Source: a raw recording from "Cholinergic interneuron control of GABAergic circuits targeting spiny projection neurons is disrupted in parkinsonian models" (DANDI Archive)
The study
The authors ask how striatal cholinergic interneurons, which release acetylcholine, control GABAergic circuits onto spiny projection neurons, comparing control mice with Parkinson's disease models.

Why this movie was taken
It is one of many repeated trials made to measure electrically evoked acetylcholine release in control and model mice; it was not picked for what it shows. A live 280 µm sagittal slice from a male C57BL/6 mouse (keyword: dopamine depletion; exact model not stated) was imaged by two-photon microscopy. GRAB-ACh3.0 is a membrane sensor that brightens when it binds extracellular acetylcholine. Left: fluorescence, fixed linear contrast. Right: dF/F against the 3 s before the pulse, black -20%, white +150%, same scale in every clip of the study. The field is a 50 µm disc; corners and central dot are unscanned. Pixels are 0.13 µm. The clip has 240 frames over 0 to 12.28 s, about 0.05 s apart. One electrical pulse is logged at 4.95 s, from a bipolar electrode outside the field. Frames are smoothed over three frames and in space, so brief or fine changes are blurred. Motion and bleaching are not corrected; fine flicker is photon noise. No structure is labelled.

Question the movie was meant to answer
Does the acetylcholine signal change after a single pulse in this slice, and if so when, how much, where and for how long?

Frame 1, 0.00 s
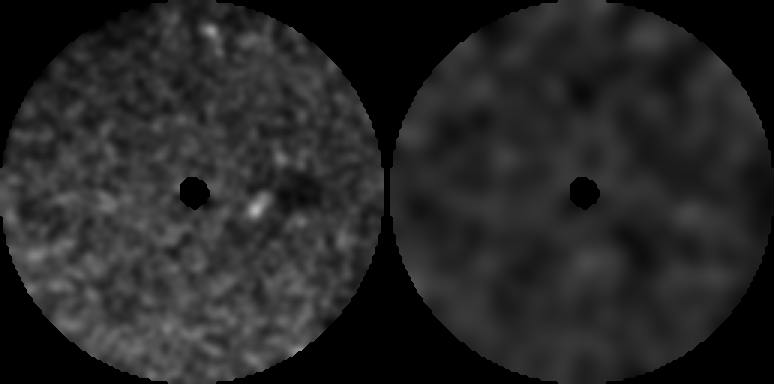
The tissue is living striatal neuropil, a dense mesh of spiny projection neuron dendrites, axons and glia threaded by the axons of cholinergic interneurons. These interneurons are only a few percent of striatal neurons, but their arbors are very dense. In other slice work they fire spontaneously, acetylcholinesterase clears their transmitter quickly, and muscarinic autoreceptors and dopamine D2 receptors restrain release. Losing dopamine could therefore alter how much acetylcholine each impulse releases. The coming pulse should excite local axons together, and GRAB-ACh3.0, built on a muscarinic receptor, will report the acetylcholine that reaches sensor-bearing membranes.

For now the slice is unstimulated. The sensor glows dimly throughout the neuropil, as expected for fine membranes packed below resolution. One dark patch a few micrometres across excludes it, probably a cell body, small vessel or fibre bundle, and the compact bright spot beside it may be sensor-rich membrane or autofluorescence. Relative fluorescence is low everywhere, near or slightly above the later pre-pulse reference, with faint mottling that a single frame cannot separate from photon noise. No release site stands out. Tonic acetylcholine may occupy some sensor, but dF/F, being relative, cannot reveal its absolute level.

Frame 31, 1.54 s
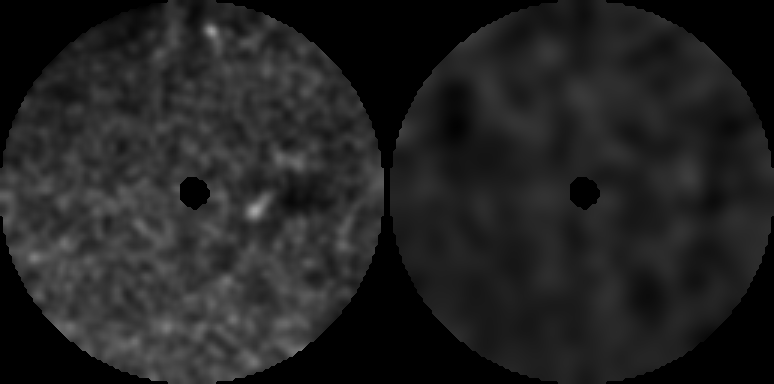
The unstimulated neuropil produces no acetylcholine event that rises above the flicker. Faint patches in the sensor's relative signal reshuffle within a quarter second and never recur in one place, so the mottling noted at the start is best read as photon noise rather than release sites. The whole field settles from about 7% above its reference level to 1-2%, mostly in the first second. Other slices of this study, controls included, settle in the same way as scanning begins, so early bleaching is the likely cause, though a small fall in ambient acetylcholine cannot be excluded.

If the interneurons are firing spontaneously, as they do in other slices, their release is probably too asynchronous, small or quickly cleared to lift the sensor visibly in single frames; silent interneurons would look the same. The sensor-poor patch and the bright spot beside it keep their positions, so the tissue is stable enough for a later change to be compared at the same sites.

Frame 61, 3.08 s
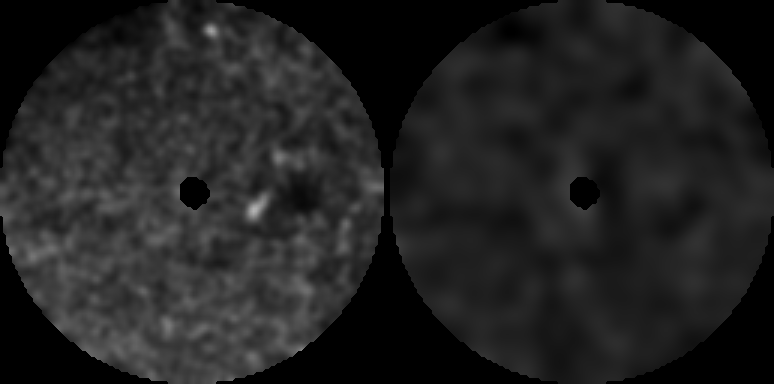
The striatal neuropil stays close to its unstimulated level, and the sensor reports no acetylcholine transient that can be told from the flicker. The field average wavers by 2-3%, most clearly for a moment near 1.7 s, but so small a change in one trial could be instrumental. Faint patches of relative signal, including one near the centre at the end, are no larger or longer-lived than before. The settling continues at a slower pace, a little under 1% per second, as gradual bleaching would give; a slow fall in ambient acetylcholine would look similar.

Most of this stretch falls within the 3 s reference period, so a relative signal near zero is partly built in. What it does show is that no synchronous release large enough to stand out occurred while the baseline was being set. Release and clearance may be nearly in balance, or the local cholinergic axons may be nearly silent. The bright spot beside the sensor-poor patch holds steady, and whether it is sensor-bearing membrane or autofluorescence may become clearer if the pulse changes it.

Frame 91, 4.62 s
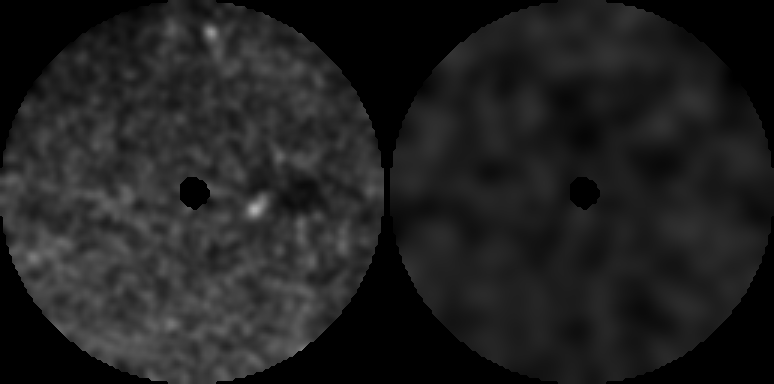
The neuropil shows no visible change in acetylcholine right up to the last third of a second before the pulse. The sensor's relative signal stays near its reference level, and its faint patches keep moving from frame to frame without growing or persisting. The sensor-poor patch and its bright neighbour also hold their places.

With no field-wide release seen since recording began, the cholinergic axons probably meet the pulse with their vesicle supply little depleted by recent synchronous activity. Autoreceptor inhibition from such activity should likewise be small, although ambient acetylcholine could still restrain release through muscarinic receptors without changing this relative signal. The level is flat enough that a rise locked to 4.95 s and well above the flicker could be attributed to evoked release rather than drift. A response of only a few percent confined to a small site would be hard to tell from noise in one trial.

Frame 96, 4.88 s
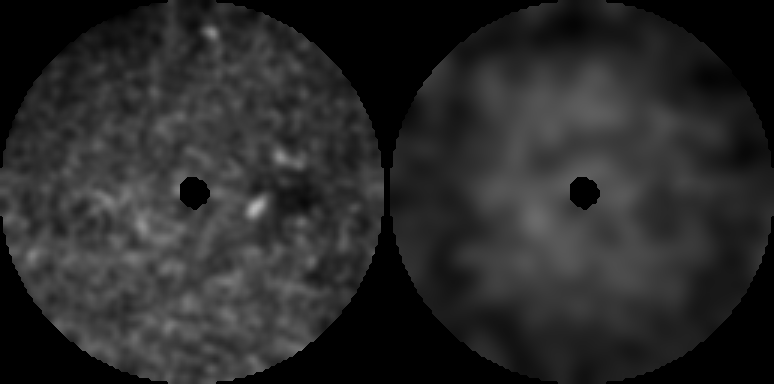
The cholinergic axons have probably just released acetylcholine together. The sensor's relative signal stays flat through 4.83 s, then jumps within one frame to 25-30% above baseline across the inner neuropil, far beyond earlier flicker. This label precedes the 4.95 s pulse, but three-frame smoothing mixes in a quarter of the following frame, so it does not show release before stimulation; the scan that contributes this light must have been more than 100% above baseline near the centre.

The rise covers many micrometres at once, as expected if the pulse excites many axons whose acetylcholine overlaps between release sites. The lagging rim is probably not slower tissue: a round field with an unscanned centre suggests a spiral scan, and if it runs inward, the rim was read before the pulse and the centre after it. Outward diffusion from a central source would also give this shape, but the next frames should then show a spreading front. The same lag appears in other slices of the study, controls included, which favours scan timing. The sensor-poor patch gains less light than nearby neuropil, fitting sparse sensor membrane there.

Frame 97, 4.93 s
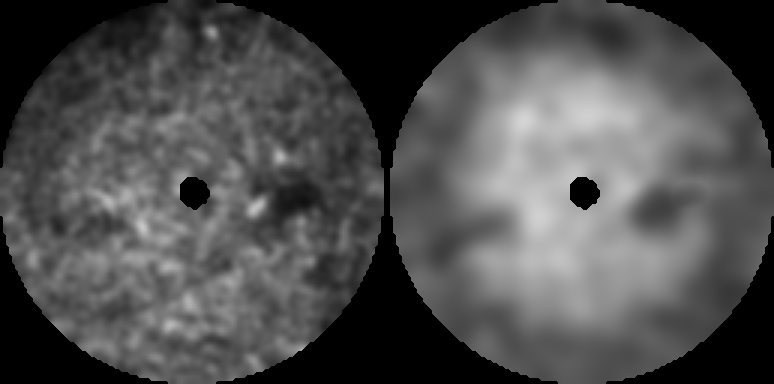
The cholinergic axons' evoked acetylcholine is now reaching sensor throughout the field, and GRAB-ACh3.0 has climbed to roughly double its baseline across the inner neuropil. Allowing for the three-frame smoothing, the inner neuropil had already gained more than 100% in the first scan after the pulse, so most of the binding took about 50 ms or less. In other slices this sensor's rise takes about 0.1 s (PMC9363114), so the slope still cannot separate brief release from release continuing for tens of milliseconds.

The rim has risen to about a third above baseline, close to the level the inner neuropil had one frame earlier, while the boundary between them has hardly moved. That favours the scan-timing explanation; acetylcholine diffusing from a central source should have pushed the boundary outward.

Two places respond weakly. One covers the sensor-poor patch and its bright neighbour, which barely brightens, so that spot is now more likely autofluorescence than responsive membrane. The other, on the opposite side of the centre, could be a cell body, fibres or locally sparse release; its persistence will help tell it from noise.

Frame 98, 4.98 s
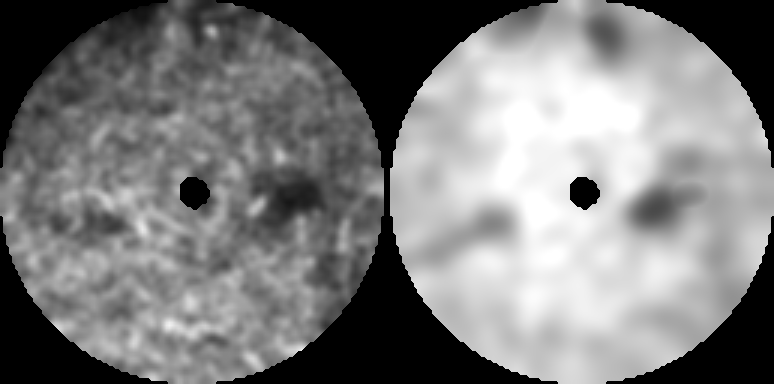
Evoked acetylcholine now occupies sensor across the whole field: GRAB-ACh3.0 averages about 120-140% above baseline in the inner neuropil, and the rim has climbed from about a third to roughly double its baseline in one frame. This near-uniform catch-up fits widespread release sampled at different scan times better than a wave diffusing from the centre.

The weak site opposite the sensor-poor patch persists as a narrow band ending in a rounded spot, so it is probably a real structure rather than noise. It is not simply short of sensor: its resting fluorescence equals that of its surroundings, yet the rounded end rises only about 60%, half as much as the neuropil. Part of its light must come from something that does not respond, perhaps sensor held inside a cell body or thick process, or less acetylcholine reaches it.

The sensor-poor patch itself roughly doubles its small fluorescence, so the little sensor there meets acetylcholine too. The weakest response centres on the bright spot beside it, which gains only about 15%, and another compact bright spot near the rim also barely responds. Both are probably autofluorescent, perhaps lipofuscin, whose constant light dilutes the relative change; neither need mark a place without acetylcholine.

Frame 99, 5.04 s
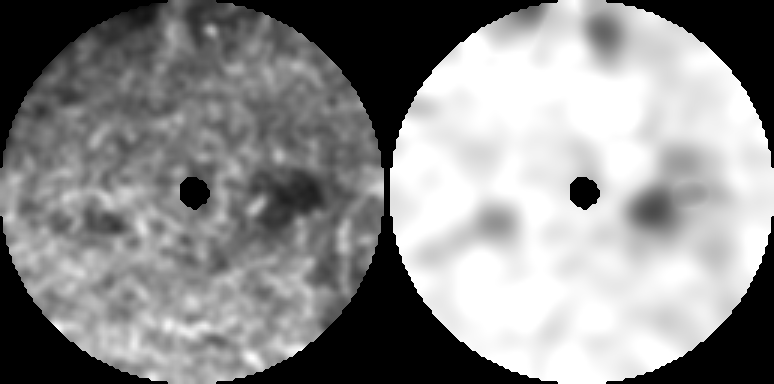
The evoked response is at its peak. Raw fluorescence, which is not clipped, averages 136% above baseline over the whole field, although about a quarter of the relative map sits at its display ceiling. The rim gained most over this frame, rising from roughly double baseline to match the interior, while neuropil around the centre levelled off. With rim and interior now matched, the earlier lag looks like scan timing rather than a local difference in release.

The levelling means that sensor binding is now close to balanced by unbinding, probably because release from the single volley is over. How long free acetylcholine persists is unknown: modelling of striatum suggests that diffusion dilutes it near release sites and that acetylcholinesterase matters more over longer distances and times (PMC8878708). The peak alone cannot show whether the sensor is saturated, since its maximum in this tissue was not measured.

The weak sites keep their positions, and the band with its rounded end has brightened only modestly, its end reaching about 60%. It peaks with its surroundings, so a fixed structure with some unresponsive light explains this better than acetylcholine spreading slowly into it.

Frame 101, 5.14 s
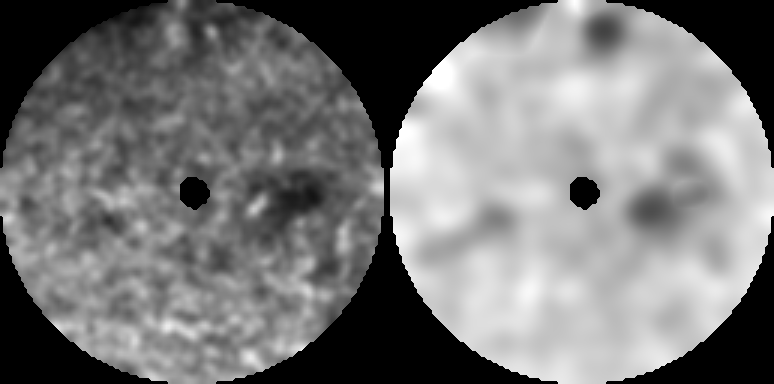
Acetylcholine is now leaving the sensor faster than it binds, so the evoked response has passed its peak within about 0.1 s of the pulse. GRAB-ACh3.0 falls over two successive frames from a field average of 136% to about 110% above baseline, and to 100-105% in the inner neuropil.

The cholinergic axons therefore show no sign of sustained release after the single volley. Diffusion and acetylcholinesterase are both probably removing free transmitter; in other striatal slices, a drug that inhibits the enzyme prolongs this sensor's signal after one pulse without changing its peak significantly (PMC13449880). Slow unbinding from the sensor could also shape the fall, and one decay cannot divide it among these steps.

Much of the rim remains brighter than the interior, some of it still near the ceiling. Having lagged on the rise, it now lags on the fall, as expected if the rim is read earlier in each scan, though slower local clearance is not excluded. The fall is otherwise broad, with no retreat toward release sites. The bright, probably autofluorescent spots hardly change, fitting a constant light source.

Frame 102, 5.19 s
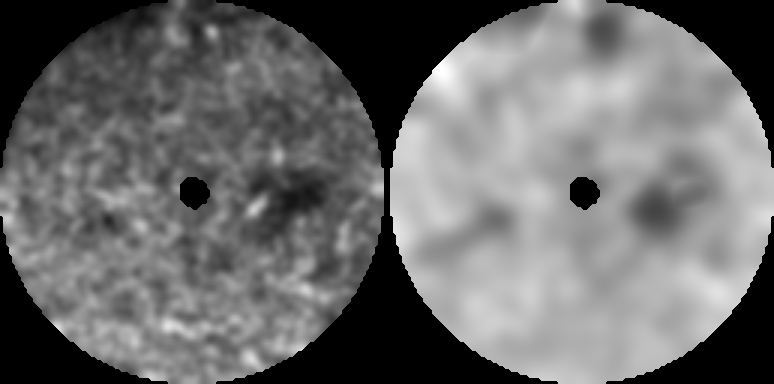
Acetylcholine keeps coming off the sensor throughout the neuropil, with nothing to suggest a second release. Over this one frame GRAB-ACh3.0 falls from a field average of about 110% to 94% above baseline, and to just under 90% in the inner neuropil. Losing about a seventh of the response in 50 ms would, if exponential, mean a time constant of about 0.33 s. Off times reported for this sensor in other slices are longer, 0.9-3.7 s (PMC9363114), so the decay seen here sets an upper limit on both clearance of acetylcholine and unbinding, without showing which is slower. Some residual acetylcholine rebinding could also prolong it.

The weakly responding narrow band and its rounded end dim together with their surroundings. Acetylcholine seeping slowly into them should have produced a later peak, so this favours a fixed structure whose light is partly unresponsive. The rim also falls but stays somewhat brighter, with one patch still near the display ceiling; scan timing probably explains the general lag, while that patch may be locally stronger release or noise.

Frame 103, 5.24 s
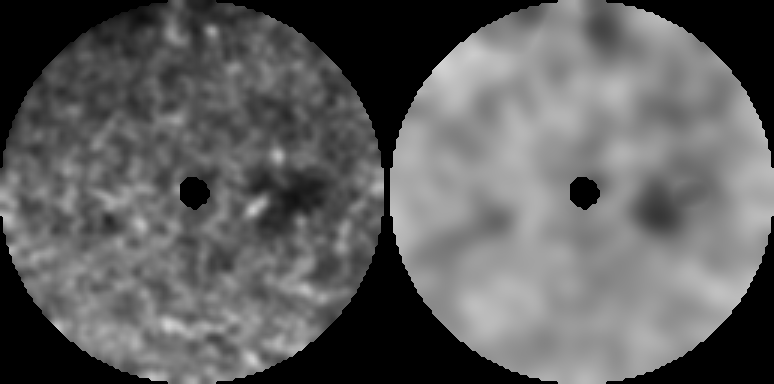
Acetylcholine continues to leave the sensor across the neuropil, at a slightly greater fractional rate than before. GRAB-ACh3.0 drops from a field average of about 94% to 79% above baseline, losing about a sixth in 50 ms where the previous step lost a seventh. The decay therefore starts gently and steepens, which residual acetylcholine rebinding, or a sensor occupied close to its limit at the peak, could produce; the smoothing rounds the top as well. No new rise interrupts it, so there is no sign of the interneurons firing a second synchronous burst.

The rim patch that was near the display ceiling falls to about 100-110%, nearer to neighbouring rim tissue at about 85%. That makes a lasting hotspot of release unlikely; noise in weakly labelled tissue probably contributed to its brightness. The weakly responding band loses a similar fraction to its surroundings, so its contrast shrinks with the response, as expected for a fixed structure sampled during a shared decay.

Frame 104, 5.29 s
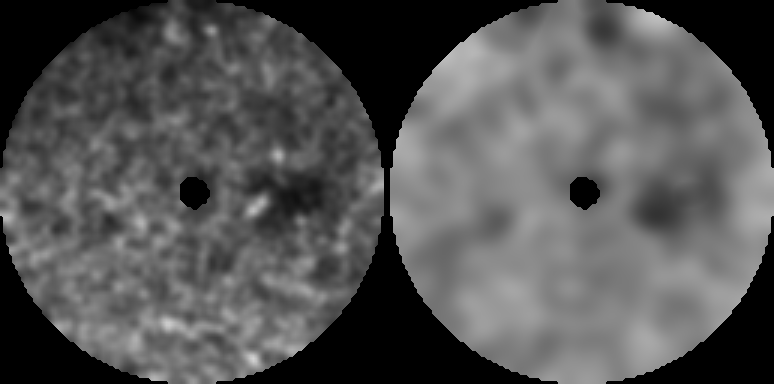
The striatal neuropil has now lost half of its evoked sensor response, about a quarter of a second after the peak. GRAB-ACh3.0 falls from about 79% to 66% above baseline, against a peak of 136%. Since 5.14 s, the decline fits a time constant of 0.3 s. Free acetylcholine probably falls faster than this signal, because unbinding from the sensor can only lengthen it, so the pulse that native receptors experienced was probably briefer, by an amount this movie cannot give.

The decay remains shared across the neuropil, without a shrinking source or a second field-wide rise. One small rim patch brightens against the trend, but it lies where baseline fluorescence is low and photon noise inflates relative change, so a single frame does not support new release. Neuropil beside the sensor-poor patch dims somewhat more than average, which could likewise be noise in weakly labelled tissue.

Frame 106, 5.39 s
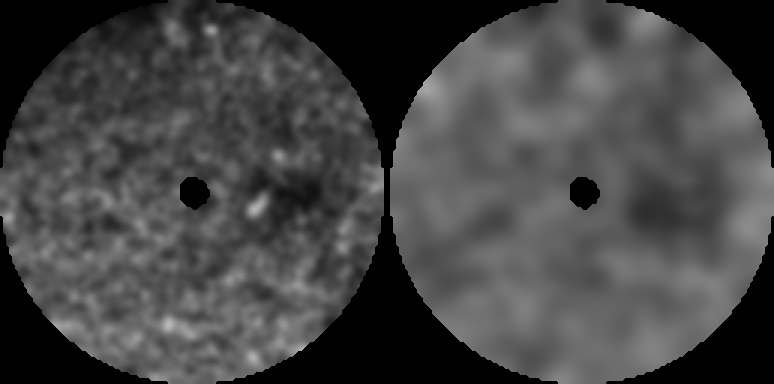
Acetylcholine keeps unbinding across the whole neuropil, and the sensor's fractional loss is not slowing. GRAB-ACh3.0 falls from about 66% to roughly 55%, then to about 45% above baseline, leaving a third of the peak some 0.45 s after the pulse. Over these two frames the time constant is about 0.27 s, close to the earlier 0.3 s.

If much residual acetylcholine were rebinding, or the axons were still releasing it, the decline should begin to flatten; neither is evident yet. This fits a brief release followed by clearance, with hydrolysis, diffusion and sensor unbinding together setting a pace that cannot be divided among them here.

The rim patch that had brightened fades again, supporting noise over new release. The compact spot beside the sensor-poor patch stays bright in raw fluorescence while the neuropil around it dims, strengthening the case for autofluorescence.

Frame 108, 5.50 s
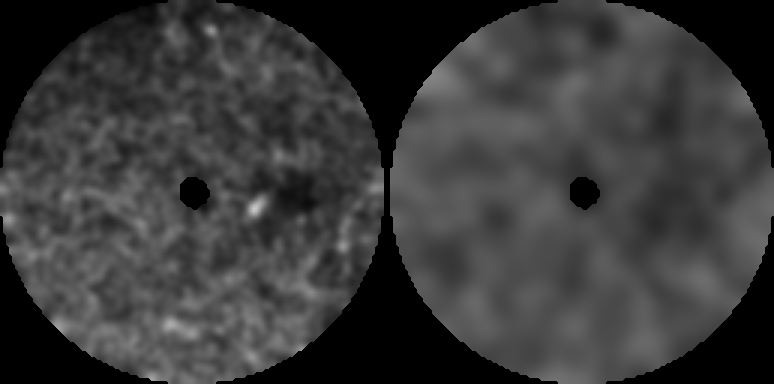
Acetylcholine is still leaving the sensor across the neuropil at almost the same proportional rate, with no late release to prop it up. GRAB-ACh3.0 falls from about 45% to 37%, then to about 31% above baseline, leaving under a quarter of the peak 0.55 s after the pulse. The time constant remains near 0.27 s, so a slow tail of rebinding acetylcholine is not yet evident; one brief release followed by clearance and unbinding still explains the decline most simply.

The weak area around the autofluorescent spot hardly falls while responsive neuropil sinks toward it, as expected where little of the light comes from responding sensor. The band opposite is fading into the flicker. The rim remains slightly brighter, probably from scan timing.

If the interneurons pause after the volley, as they can in other work, ambient acetylcholine might dip below baseline. The signal is still too high to test that.

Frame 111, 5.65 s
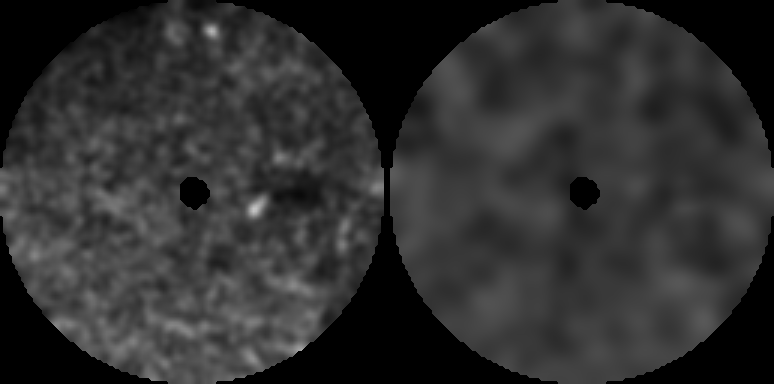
The sensor is giving up the last of its evoked acetylcholine, and the decline stays shared across the neuropil. GRAB-ACh3.0 falls from about 30% to roughly 15-20% above baseline in three small steps, leaving about an eighth of the peak 0.7 s after the pulse. The time constant is still about 0.25-0.3 s. A large slow component, from lingering transmitter or continued release by the cholinergic axons, should now stand out, and none does. A tail of a few percent could still be hidden by the flicker.

The weak area around the autofluorescent spot and the band opposite no longer stand out from the mottling, as expected for sites that differed mainly in how strongly they responded. A brighter streak between centre and rim lasts a few frames but changes shape; with three-frame smoothing, it is probably noise rather than persistent release. The signal remains above baseline, so a post-volley pause in the interneurons still cannot be judged.

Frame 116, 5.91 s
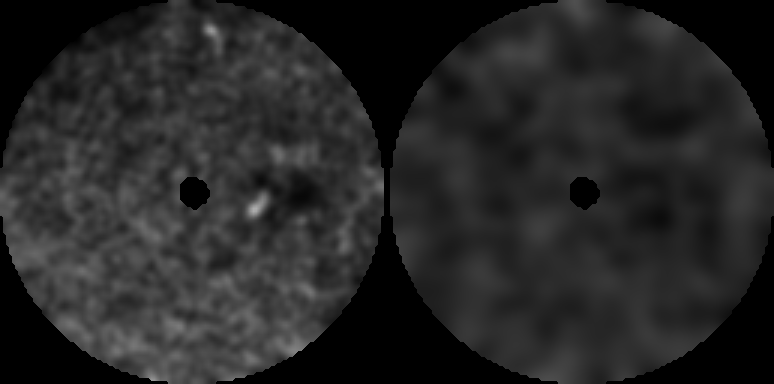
The sensor has now shed nearly all of the acetylcholine bound after the pulse, and the striatal neuropil is close to its unstimulated state about 1 s after the volley. GRAB-ACh3.0 falls in small, field-wide steps from about 18% to 6-7% above baseline, so only about 5% of the peak remains. The time constant is still 0.25-0.3 s, which argues against a sizeable slow tail from late release or poorly cleared transmitter.

The bright streak noted at 5.65 s fades within about two frames, supporting noise over persistent release. Tissue around the sensor-poor patch now reads near or slightly below baseline for a few frames. A local fall in ambient acetylcholine is possible, but the weak baseline there inflates noise and smoothing prolongs it. A pause of the interneurons should lower the signal more widely, and the rest of the field has not yet undershot.

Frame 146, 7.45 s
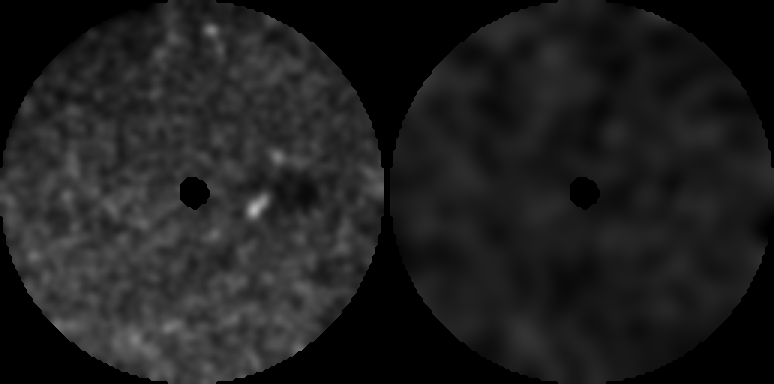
The striatal neuropil has returned to its unstimulated state, with essentially all the evoked acetylcholine off the sensor. GRAB-ACh3.0 is within 3% of its reference by 6.2 s, keeps a remnant of 2-3% to about 6.5 s and reaches the reference near 6.8 s, so one volley produced a single response lasting somewhat under two seconds, nearly all of it in the first. The small remnant could be the last slow unbinding or residual transmitter. No second field-wide rise appears, giving no sign of synchronous rebound firing by the interneurons.

By 7.2-7.45 s the field sits about 2% below the reference. A post-volley pause could lower ambient acetylcholine, but this level is where the slow decline before the pulse would have carried the signal, and no distinct dip and recovery is visible. Slow bleaching is therefore the likelier cause.

The low readings around the sensor-poor patch do not persist, and similar dark patches come and go elsewhere, supporting noise over a local fall in acetylcholine. The autofluorescent spot is unchanged, so the tissue has not visibly shifted.

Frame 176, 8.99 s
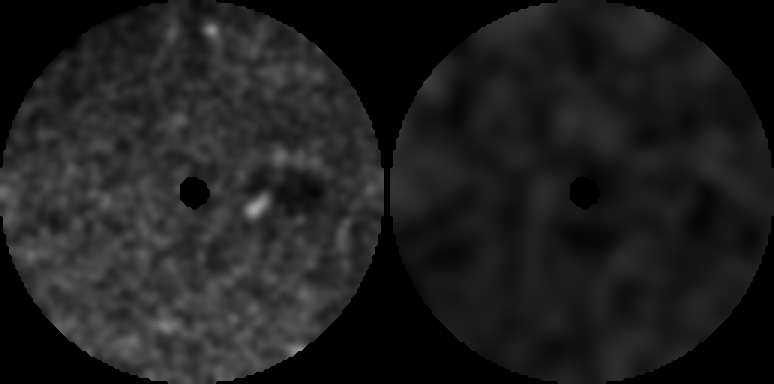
The striatal neuropil stays near rest, with one small, uncertain exception about 3 s after the pulse. Around 7.95-8.2 s the field average rises about 3% above its trend within two or three frames, most on the rim side that holds the second bright spot, at about 5%, and then mostly fades within about a quarter second. A weak spontaneous acetylcholine release could do this, since these interneurons fire on their own in other slices. It is only a few percent of the evoked response, however, and the autofluorescent spot, which hardly responded to the pulse, brightens at least as much in proportion, so a focal or instrumental fluctuation is at least as likely.

Otherwise GRAB-ACh3.0 stays 2-3% below its reference level, on the slow decline that began before the pulse. A pause of the interneurons lasting some hundreds of milliseconds should be long over, so bleaching explains this better. Asynchronous firing balanced by clearance would look the same as silence.

The sensor-poor patch seems to reach a little closer to the autofluorescent spot in the last frames. With the spot itself fixed, noise or a slight focal drift is likelier than a change in the tissue.

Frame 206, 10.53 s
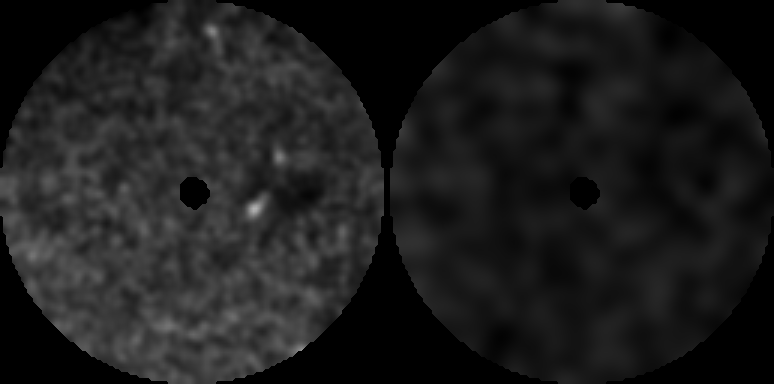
The striatal neuropil stays in its unstimulated state, and the cholinergic axons produce no visible field-wide release through more than 5.5 s after the pulse. GRAB-ACh3.0 slides from about 3% to 5-6% below its reference level, while its faint patches reshuffle without persisting. The shortfall is thus deepening at much the same pace as the decline before the pulse. That fits slow bleaching and not a brief interneuron pause, which should have recovered, though a gradual fall in ambient acetylcholine is not excluded.

The evoked response therefore left no detectable aftereffect on resting sensor signal. This does not show that the axons are ready to release fully again: vesicle depletion or autoreceptor inhibition could persist unseen, and only a second pulse would test it.

The sensor-poor patch's reach toward the autofluorescent spot shrinks and returns between frames, so noise explains it better than the focal drift suggested at 8.99 s.

